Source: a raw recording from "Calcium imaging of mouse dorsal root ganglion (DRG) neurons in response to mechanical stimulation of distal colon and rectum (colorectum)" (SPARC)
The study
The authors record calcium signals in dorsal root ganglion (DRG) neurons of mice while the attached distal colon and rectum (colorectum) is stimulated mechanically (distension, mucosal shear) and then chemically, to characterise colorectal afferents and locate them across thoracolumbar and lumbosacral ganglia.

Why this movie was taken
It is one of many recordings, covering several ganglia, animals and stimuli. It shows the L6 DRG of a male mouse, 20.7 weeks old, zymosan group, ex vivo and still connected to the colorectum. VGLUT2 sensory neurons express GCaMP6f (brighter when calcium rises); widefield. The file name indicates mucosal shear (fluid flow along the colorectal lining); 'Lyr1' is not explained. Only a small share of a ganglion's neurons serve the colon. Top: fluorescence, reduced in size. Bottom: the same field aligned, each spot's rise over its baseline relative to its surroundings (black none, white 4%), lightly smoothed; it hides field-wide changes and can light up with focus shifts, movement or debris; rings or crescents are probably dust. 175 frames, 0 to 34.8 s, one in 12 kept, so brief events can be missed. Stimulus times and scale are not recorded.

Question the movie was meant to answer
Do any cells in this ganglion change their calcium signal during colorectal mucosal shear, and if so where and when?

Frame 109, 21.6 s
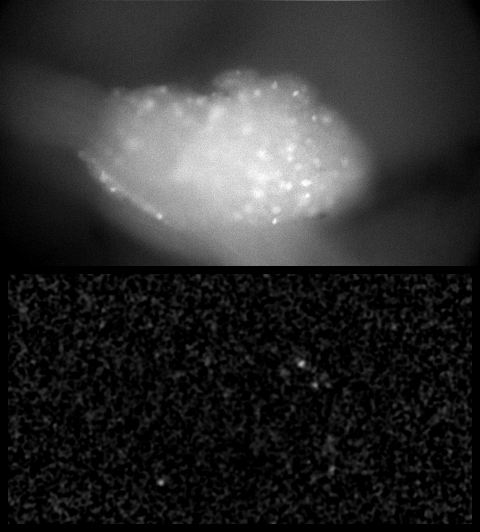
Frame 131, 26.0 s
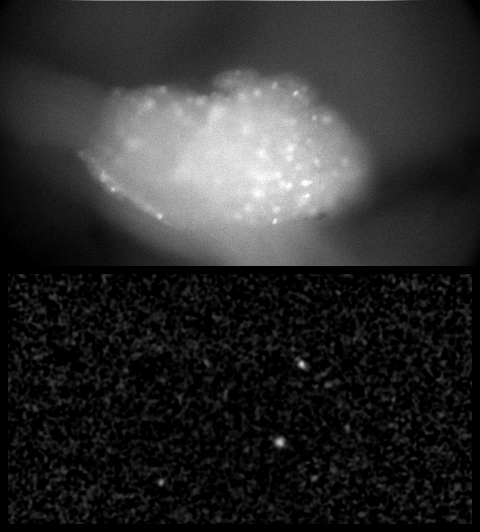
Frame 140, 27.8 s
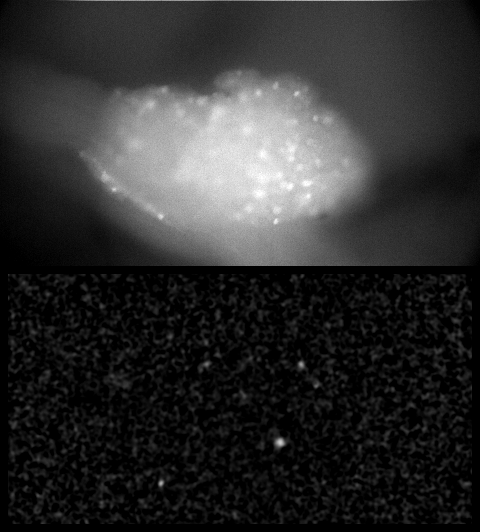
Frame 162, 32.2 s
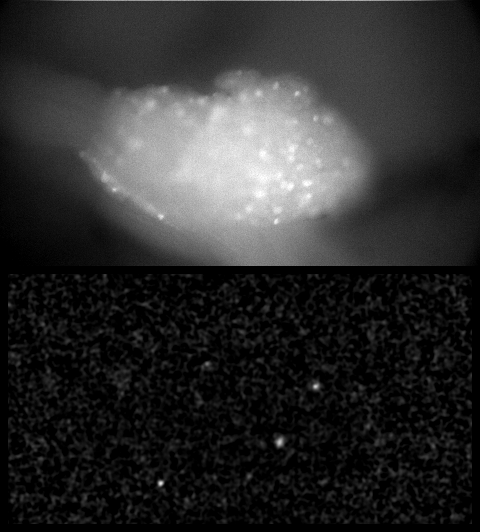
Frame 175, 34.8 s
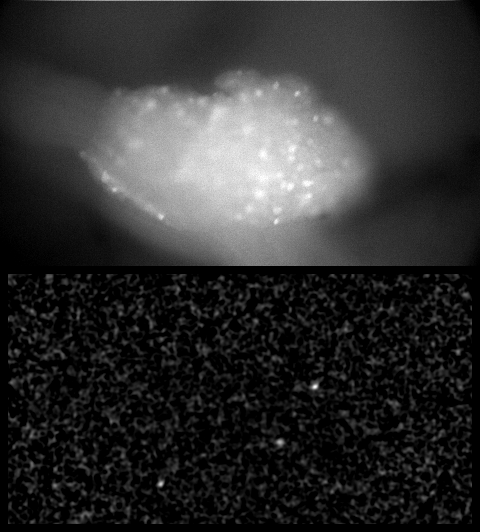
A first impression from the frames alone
A late neuron switches on slowly during the presumed stimulus and keeps discharging after its presumed end. Seen: signal emerges at about 23.6-23.8 s, climbs over about two seconds to roughly 3%, passes through the release at 27.4-27.6 s without decay, and remains at about 2-2.5% at 34.8 s. The onset is about 18 s after the tug, with no displacement at that moment. Inference: this does not fit direct gating by flow. Options are mediators released by the mucosa (ATP or serotonin), delayed gut contraction, after-discharge in a sensitised fibre, or spontaneous firing. The zymosan group makes sensitisation worth testing, but one movie cannot show it.

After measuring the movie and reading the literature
Late steady neuron: real, link to flow unproven
One nerve cell of the seven active spots switched on about 18 seconds into presumed gut flushing and stayed on; in another recording the same spot switched on about when the tissue began to move and again stayed raised, so the late timing is not tied to flow, but no unstimulated recording exists to show that the activity is its own.

What could not be tested comes first: there is no unstimulated recording of this ganglion, valve times are missing, and nothing was blocked or filmed in the gut. The cause of this event is therefore open.

What is seen is firm. One of seven active spots in this movie brightens from 23.4 +- 0.1 s with a time constant near 1 s, reaches 3.2% by 25-27 s, does not fall at the tissue release at 27.4 s, and is still 3.1% up at the end. The change is over three times that of any other of 157 bright spots; the spot is round and the tissue around it is still. It is present in the unprocessed fluorescence, so the display did not create it. Reduction in size and widefield haze dilute it, and one frame in 12 hides spikes. Continued spiking is an inference: single-spike transients last about 1.3 s in this system, so an 11 s plateau implies continued calcium entry.

The first reader held that the delay does not fit direct gating by flow and listed several causes. The delay did not repeat in the one other shear movie (0 of 1), though that cell match is geometric and a tonically active cell would look flat. In the distension movie of the same plane, the same spot makes a 2.6% step and holds, without following the four steps that another cell follows. Thus both of its steps ignore the stimulus course, while two Lyr2 movies show none.

Does the distension step precede stimulation? The fit says 3.7-4.3 s, against first displacement at 4.8 s, for every region, window and registration tried. But the early readings average about 0.9%, and among 193 spots an inactive one reached 1.11% and an edge spot 0.84%. Pressure may also rise before visible movement. The lead is suggestive, not proof. Stronger signs of ongoing activity come from other cells: 2 of about 24 census entries in the four same-ganglion movies are active before displacement (3.2 s and 0 s); the other 22 start after it.

I put ongoing firing that coincided with shear at about 50%, a slow or tonic mechanical response at 28%, mediators or sensitised after-discharge at 12%. The zymosan treatment cannot be implicated.

The source paper reports no such event, and its band-pass for shear would suppress a plateau. The nearest work I opened images spontaneous activity in L4 ganglia, commoner in inflammation. What remains new is one example in a gut-attached L6 ganglion. The practical lesson is that a late rise in one shear run should not be counted as a shear response without a repeat and an equally long unstimulated baseline.

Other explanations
1. Slow or tonic mechanosensory response with variable latency, including contraction or filling (about 28%). For: distension rise within a second of the movement; both rises near stimuli. Against: fitted onset 0.5-1 s early, steps and release not followed, delay not repeated (0 of 1). Missing test: valve or pressure trace, gut film.
2. Mucosal mediators (ATP, 5-HT) or sensitised after-discharge (about 12%). For: slow onset, persistence, zymosan group. Against: nothing direct. Missing tests: receptor block, saline animals; none run.
3. Non-colonic or injured afferent (about 7%). Colorectal neurons are under 10% of L6. Missing test: back-labelling.
4. Motion, focus, dust or brightness artefact (about 3%). Against: flat displacement, round spot, three times any other of 157 spots.

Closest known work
Nearest: PMC11017743 (opened): spontaneous calcium activity in mouse L4 DRG in vivo, predicted in 31.5% of neurons in CFA versus 10.2% in control, mostly silenced by nerve lidocaine. Same: ongoing DRG activity seen by GCaMP. Different: hind paw, GCaMP6s, in vivo. Left as new: only one example in a gut-attached L6 ganglion, cause untested.
PMC6513768 (opened): same laboratory and preparation, distension and shear, 27 s runs; no delayed or ongoing class in the passages read.
PMC7991386 (opened): same system; not reported.
PMC3791392 (opened): maintained discharge in colonic afferent endings under maintained stretch, none in slack colon. Same: sustained afferent activity; different: tracks stretch, endings. It somewhat favours rival 1.
PMC5117853 (abstract only): inflammatory mediators alter cutaneous afferents.

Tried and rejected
- Motion or focus artefact: rejected.
- Repeat of the 18 s delay: not found at the matched soma; A and E1 are detected there by the same method. Match is by affine map (residuals up to 2 px), and a tonically active cell would look flat.
- Lyr2 as a simultaneous view: rejected.
- Pre-displacement onset as proof of spontaneity: downgraded after the 193-spot check.
- My earlier statement that the reader's refuting condition was 'largely met': withdrawn; partly met.
- My earlier use of the L5 cell switching on at about 31 s as support: dropped as evidence on spontaneity, since its stimulus times are unknown.
- L, N and F as support: not used; L is on a bright edge and follows displacement in Lyr2 shear, N and F are weak.
- Zymosan effect: not testable; no saline movie opened.

